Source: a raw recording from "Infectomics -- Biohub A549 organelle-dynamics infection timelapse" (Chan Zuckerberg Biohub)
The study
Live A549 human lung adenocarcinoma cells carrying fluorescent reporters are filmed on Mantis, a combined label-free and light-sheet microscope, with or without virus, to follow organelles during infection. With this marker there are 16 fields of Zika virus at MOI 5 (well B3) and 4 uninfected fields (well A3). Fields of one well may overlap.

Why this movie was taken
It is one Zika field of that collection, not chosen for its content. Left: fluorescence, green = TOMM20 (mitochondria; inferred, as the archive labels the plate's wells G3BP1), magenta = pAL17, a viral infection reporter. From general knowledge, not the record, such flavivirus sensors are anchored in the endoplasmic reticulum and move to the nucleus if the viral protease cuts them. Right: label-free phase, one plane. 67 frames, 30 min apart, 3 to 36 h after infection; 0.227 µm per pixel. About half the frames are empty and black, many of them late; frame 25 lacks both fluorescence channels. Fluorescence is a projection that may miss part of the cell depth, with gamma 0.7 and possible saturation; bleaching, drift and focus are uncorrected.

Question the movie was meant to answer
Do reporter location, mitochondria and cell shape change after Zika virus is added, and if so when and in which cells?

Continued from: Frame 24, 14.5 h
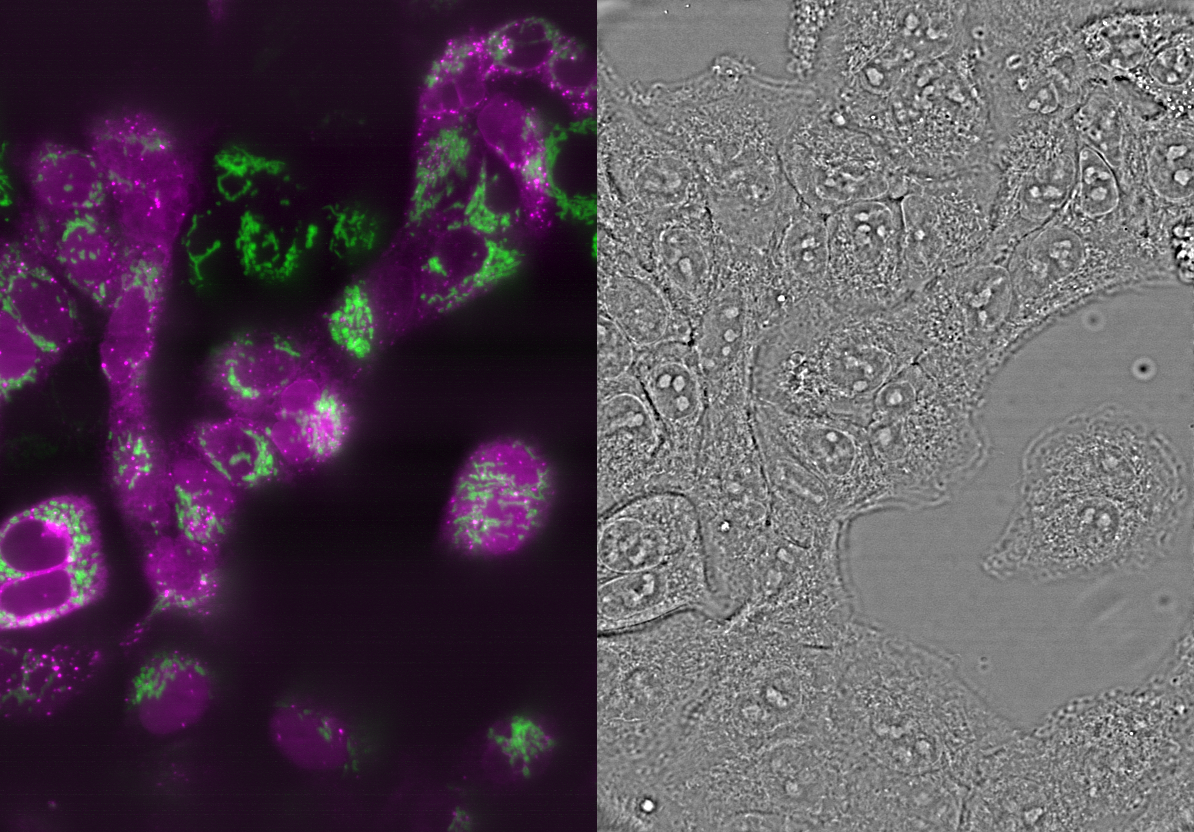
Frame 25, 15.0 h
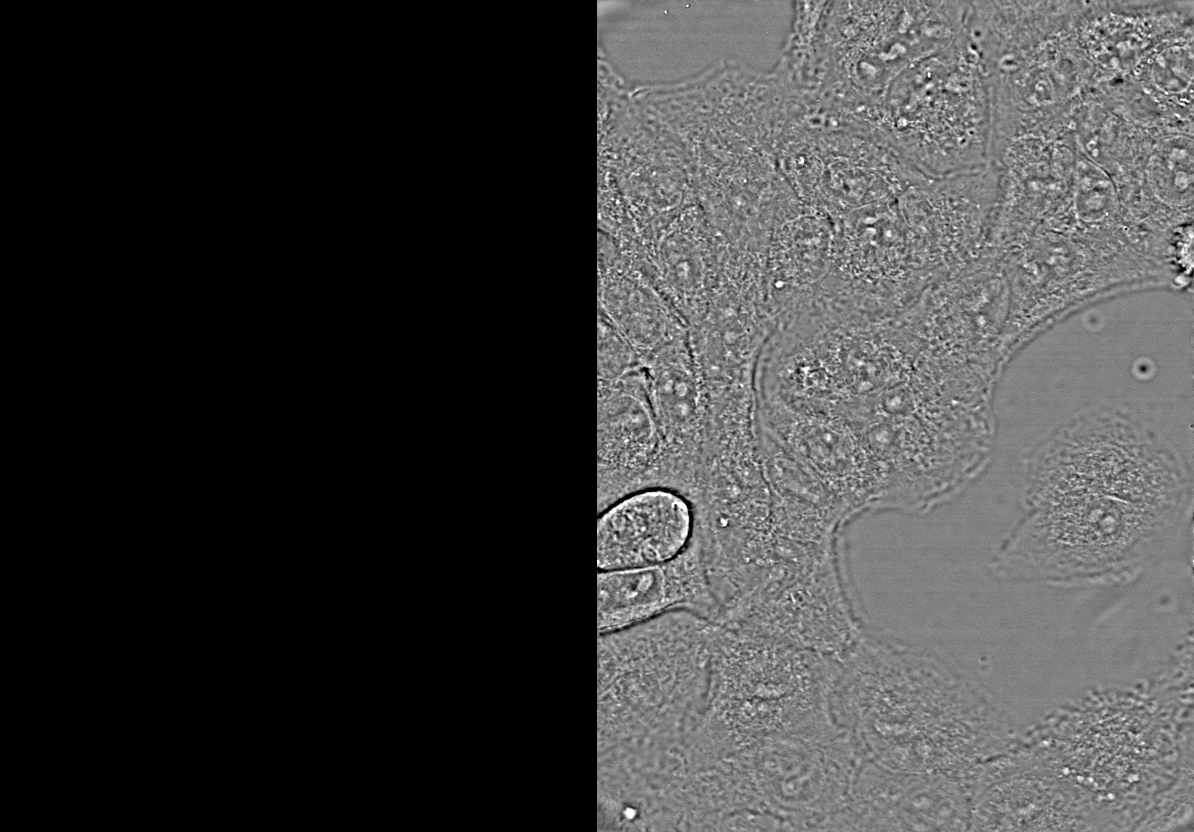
The upper cell of the brightest pair rounds up within this half hour. At 14.5 h it was spread, with a clear oval nucleus. Now it is a smooth, refractile oval, its nuclear outline is no longer distinct, and its neighbour stays spread and keeps its nucleus. Such different behaviour supports two cells rather than one binucleate cell.

Mitotic entry is the likeliest cause, because cortical actomyosin tension rounds cells this quickly and earlier rounded cells here divided. However, no chromosome plate is visible, so early detachment or virus-induced death remains possible; daughters or lasting blebs would decide it. If the nuclear envelope breaks down, later nuclear reporter in this cell could reflect division rather than protease.

A coarse, blebbing body at the right edge has been there, little changed, since 3.0 h. It is therefore probably a cell already dying or dead when filming began, not a response developing now. Other cells stay spread. Both fluorescence channels are missing, so reporter location and mitochondria cannot be judged.

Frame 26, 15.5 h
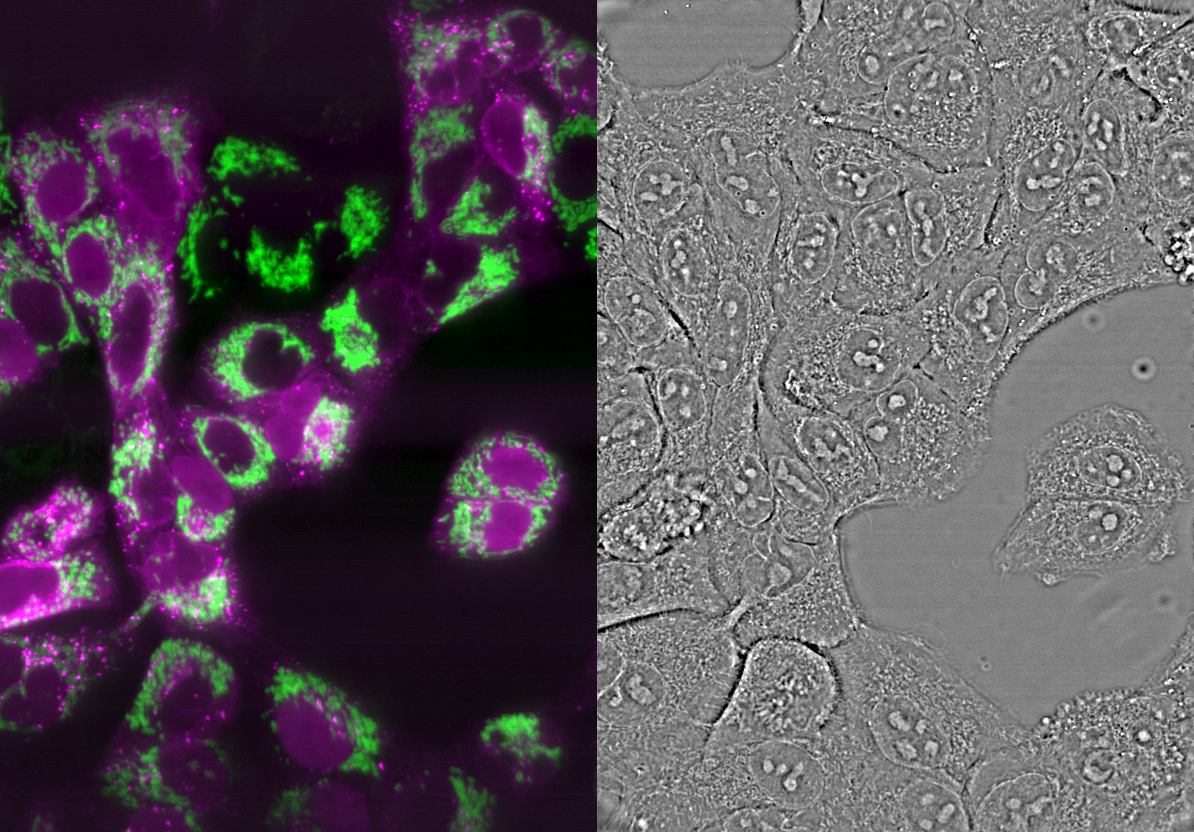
The first sustained rise in nuclear reporter probably begins here. In the isolated pair, both nuclei are about one and a half times brighter than at 12.5 h, at similarly sharp focus, and neither cell has divided. They now outshine their surrounding cytoplasm, which they had only matched before. Protease release is therefore plausible; a sensor of this design began entering nuclei about 8 h after dengue infection in other cells [PMC9640912]. The softer frame at 14.5 h prevents a closer onset. Reporter in the two-lobed nucleus only matches its level at 6 to 9 h, and the filled nucleus in the upper-right island came from a division, so those remain weak evidence. Two central-cluster nuclei inside mitochondrial rings stay dark.

The upper cell of the brightest pair turns from a smooth oval into an elongated, blebbing body within half an hour, with mitochondria as separate dots and reporter in clumps around irregular dark gaps. Blebbing needs actomyosin contraction, which acts in mitotic exit and in apoptosis. Fast rounding followed by elongation, and the recovery of earlier blebbing cells, favour mitotic exit, though separate daughters are not yet visible.

Below them, a flat cell becomes domed, and its clear nucleus gives way to coarse granules, suggesting chromosome condensation on mitotic entry. Mitochondria stay dense and threadlike in most spread cells, without general fragmentation.

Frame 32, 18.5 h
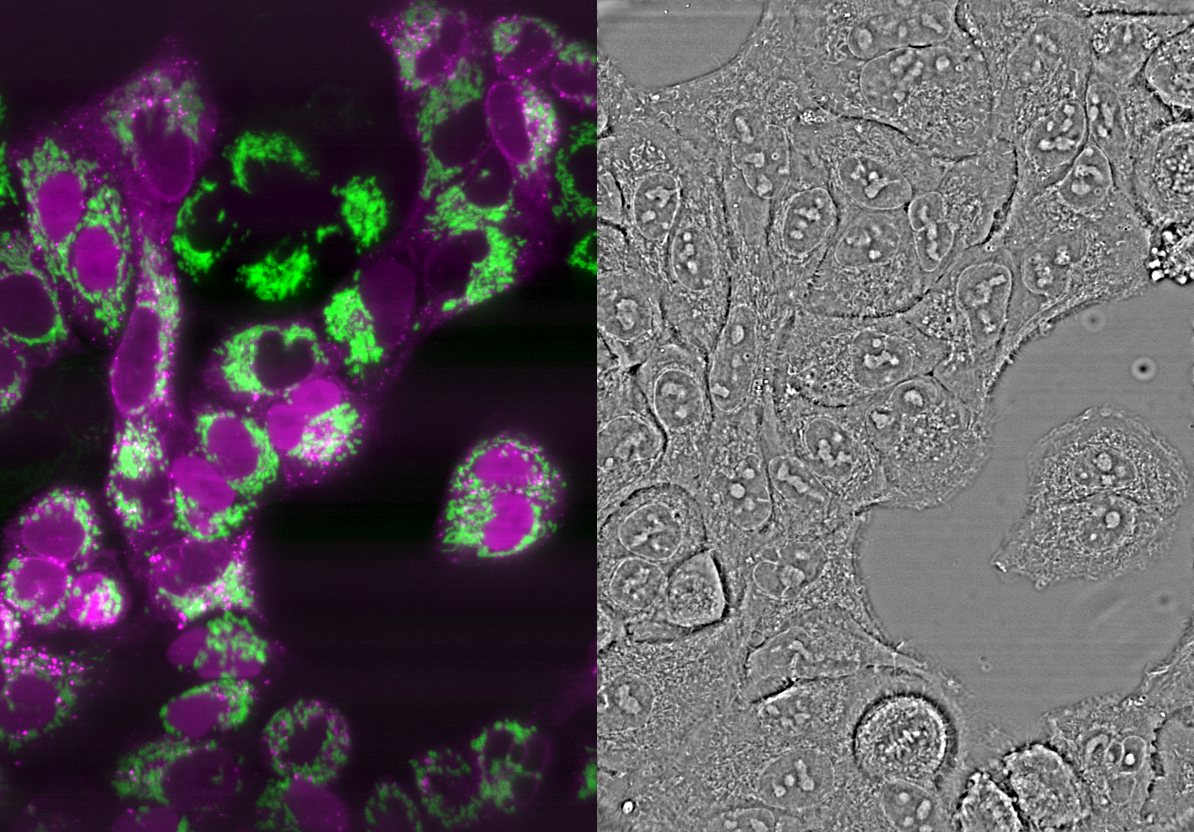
The rise in nuclear reporter now spreads through non-dividing cells. In the isolated pair it is about twice its 12.5 h level. In the central cluster, a nucleus that was dark inside its mitochondrial ring at 15.5 and 16.0 h has doubled at 18.5 h, a nucleus beside it brightens, and the two-lobed nuclei gain a little. Two adjoining cells in the island left of the elongated cell fill as well, reaching about one and a half times their 16.0 h level. All stay spread with sharp nuclei in phase, and no such filling appears in uninfected fields at this time, so viral protease release is the leading explanation. The elongated cell and the heart-shaped nucleus stay dim, so the response is uneven. Mitochondria remain networked in these cells.

Division also continues. The blebbing upper cell of the brightest pair had become two smooth bodies by 16.0 h, confirming mitotic exit, and nucleated cells occupy its site at 18.5 h. Its neighbour has given way to smaller compact cells, probably daughters. The domed cell rounded fully at 16.0 h and is replaced by two flat, reporter-filled cells, where nuclear reassembly confounds cleavage. Beside them, a previously nuclear-positive cell is in metaphase, its reporter dispersed as expected after envelope breakdown.

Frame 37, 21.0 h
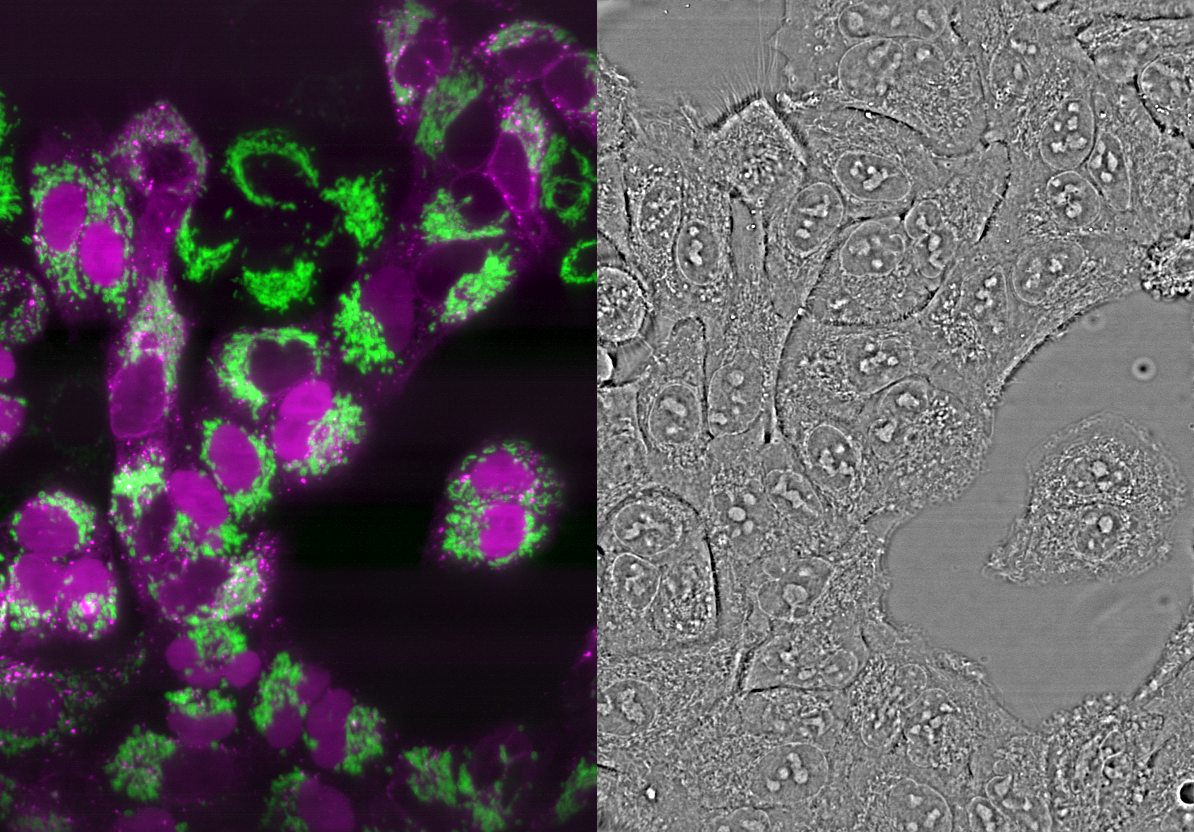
Nuclear reporter accumulation now looks sustained in particular cells, strengthening the case for Zika protease release. In the central cluster, the formerly dark nucleus inside its mitochondrial ring is brighter again at 21.0 h, while the two-lobed nucleus holds the level it reached at 18.5 h; neither cell has divided since. In the island to the left, the lower of two adjoining nuclei brightens by about a third and is now among the strongest in the field. Immediate neighbours, the heart-shaped nucleus and the elongated cell, stay dim, the latter with a reporter rim. Such contrast side by side argues against focus alone and suggests asynchronous infection, though uneven expression could contribute.

The metaphase cell, still round at 19.0 h, is replaced by two flat cells with reporter-filled nuclei by 21.0 h. They probably re-imported soluble reporter that was already nuclear before division, so infection, if present, did not prevent mitosis. One of them has two nuclear compartments, and a daughter of the domed cell has three lobes wrapped around its mitochondria, so chromosome segregation or envelope reassembly was probably imperfect.

The reporter-bearing cell above the elongated one contracts, leaving retraction fibres, with reporter and mitochondria around a dark centre; this could be mitotic entry or retraction. Mitochondria thin at 19.0 h but are dense again at 21.0 h, so no lasting loss accompanies nuclear reporter.

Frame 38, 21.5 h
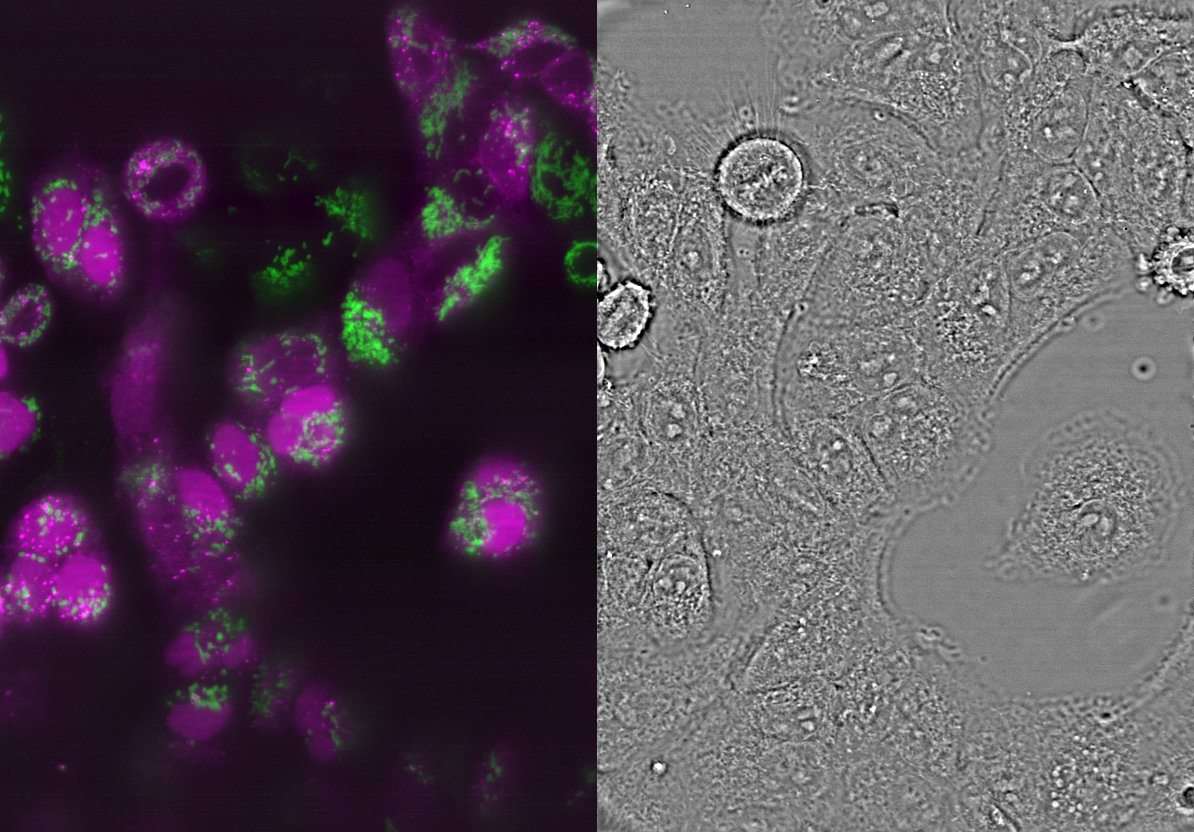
The reporter-bearing cell above the elongated one is rounding for mitosis, which settles the earlier choice against simple retraction. Within this half hour it becomes a sphere ringed by retraction fibres, with irregular condensed material at its centre in phase that is probably chromosomes. Short mitochondria and reporter puncta ring a dark centre. Freely soluble reporter should spread more evenly after envelope breakdown, so much of it is probably still membrane-bound, giving little sign of cleavage. A cell at the left edge, already fairly round at 21.0 h, looks similar, with a dark elongated centre. Mitotic entry thus continues at 21.5 h.

The ring-enclosed and two-lobed nuclei stay filled even as mitochondria thin across flat cells and phase detail softens, favouring a different focal depth over mitochondrial loss. Persistence at this depth supports true nuclear reporter, and fits protease release without proving it. Diffuse reporter over the heart-shaped nucleus and the elongated cell is probably overlying cytoplasm, so neither counts as a new conversion.

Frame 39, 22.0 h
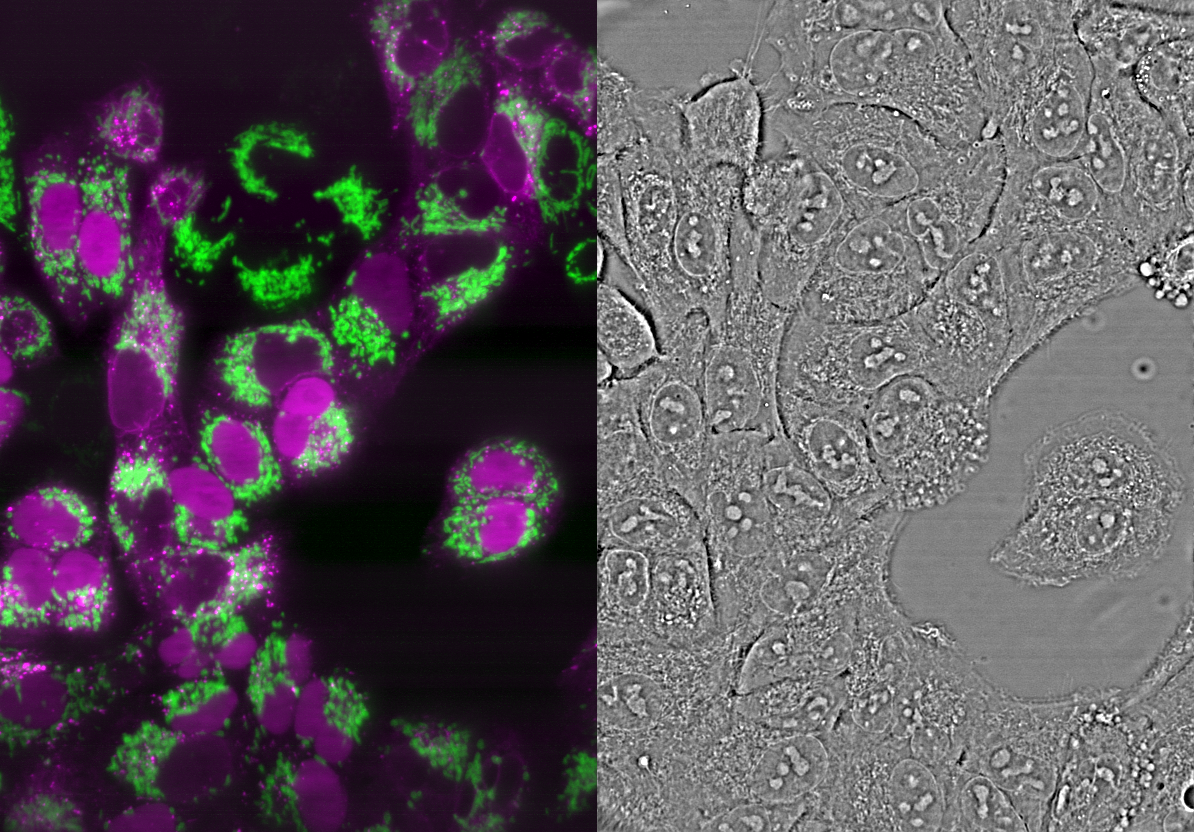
The rounded cell above the elongated one completes chromosome segregation and cytokinesis within this half hour, confirming its mitosis. Two smaller bodies replace the sphere, one still tethered by retraction fibres and the other lumpy; both hold TOMM20-labelled mitochondria. Reporter clusters around a darker centre in each, with no obvious nuclear filling, so most probably remains membrane-bound. The left-edge cell has lost its compact, rounded profile and may be re-spreading, but no sister is clear.

Sharper nuclei and dense mitochondrial networks return together, supporting focus as the cause of the earlier thinning. The elongated cell again shows a reporter rim around a dim nucleus, and the heart-shaped nucleus is also dim, while the ring-enclosed and two-lobed nuclei stay filled. This persistent contrast fits uneven protease release, though leakage remains possible.

In phase, the two-lobed cell's free margin now carries coarse beads, possibly blebs or vesicles. This could be early virus-related injury, but focus may exaggerate it, and its mitochondria remain abundant.

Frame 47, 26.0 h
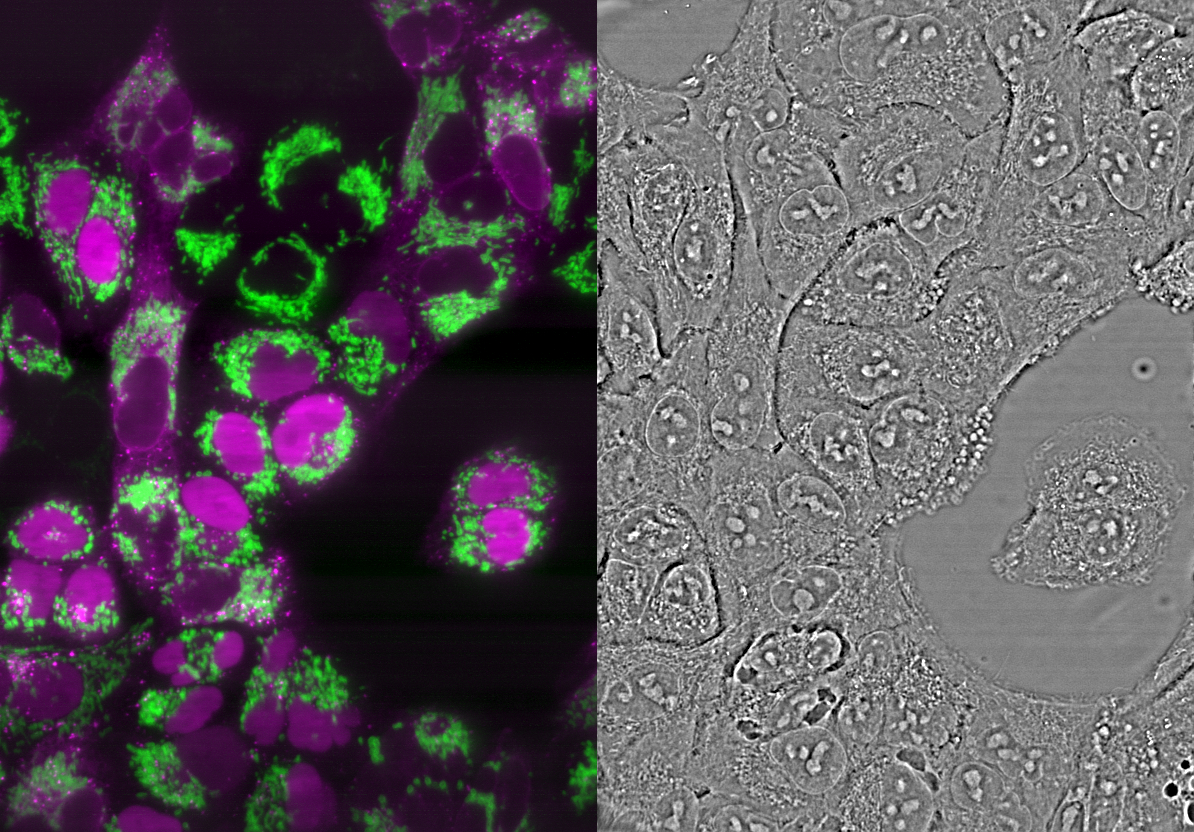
Reporter release probably spreads to another cell, and some cells that already carry nuclear reporter begin to pull in. The heart-shaped nucleus in the central cluster, dim at 22.0 h, fills gradually from about 23.5 h and has doubled by 26.0 h without dividing. The elongated cell at similar focus keeps a rimmed, dim nucleus, so a focus change explains this poorly; asynchronous Zika protease activity is likeliest. The ring-enclosed and two-lobed nuclei brighten further. In the isolated pair the lower nucleus keeps rising while the upper has levelled off, so neighbours also differ in how far they respond.

By 24.5 h, and more sharply at 26.0 h, compact cells below the central cluster, the daughters of the domed cell, retract, leaving dark gaps around their margins. Their reporter stays nuclear and their nuclei remain visible, arguing against mitosis; early virus-related injury is plausible, but division history and crowding also matter. Their TOMM20-labelled mitochondria persist.

The daughters above the elongated cell re-spread, but reporter rims now outline several rounded nuclear compartments, especially in the upper one. Probably the envelope re-formed around separated chromosome groups or a lobed nucleus, although overlapping nuclei could look similar. One daughter already looked like this at 5.0 h, and others did with well-filled nuclei at 21.0 h, so the defect follows division rather than reporter release and need not be viral.

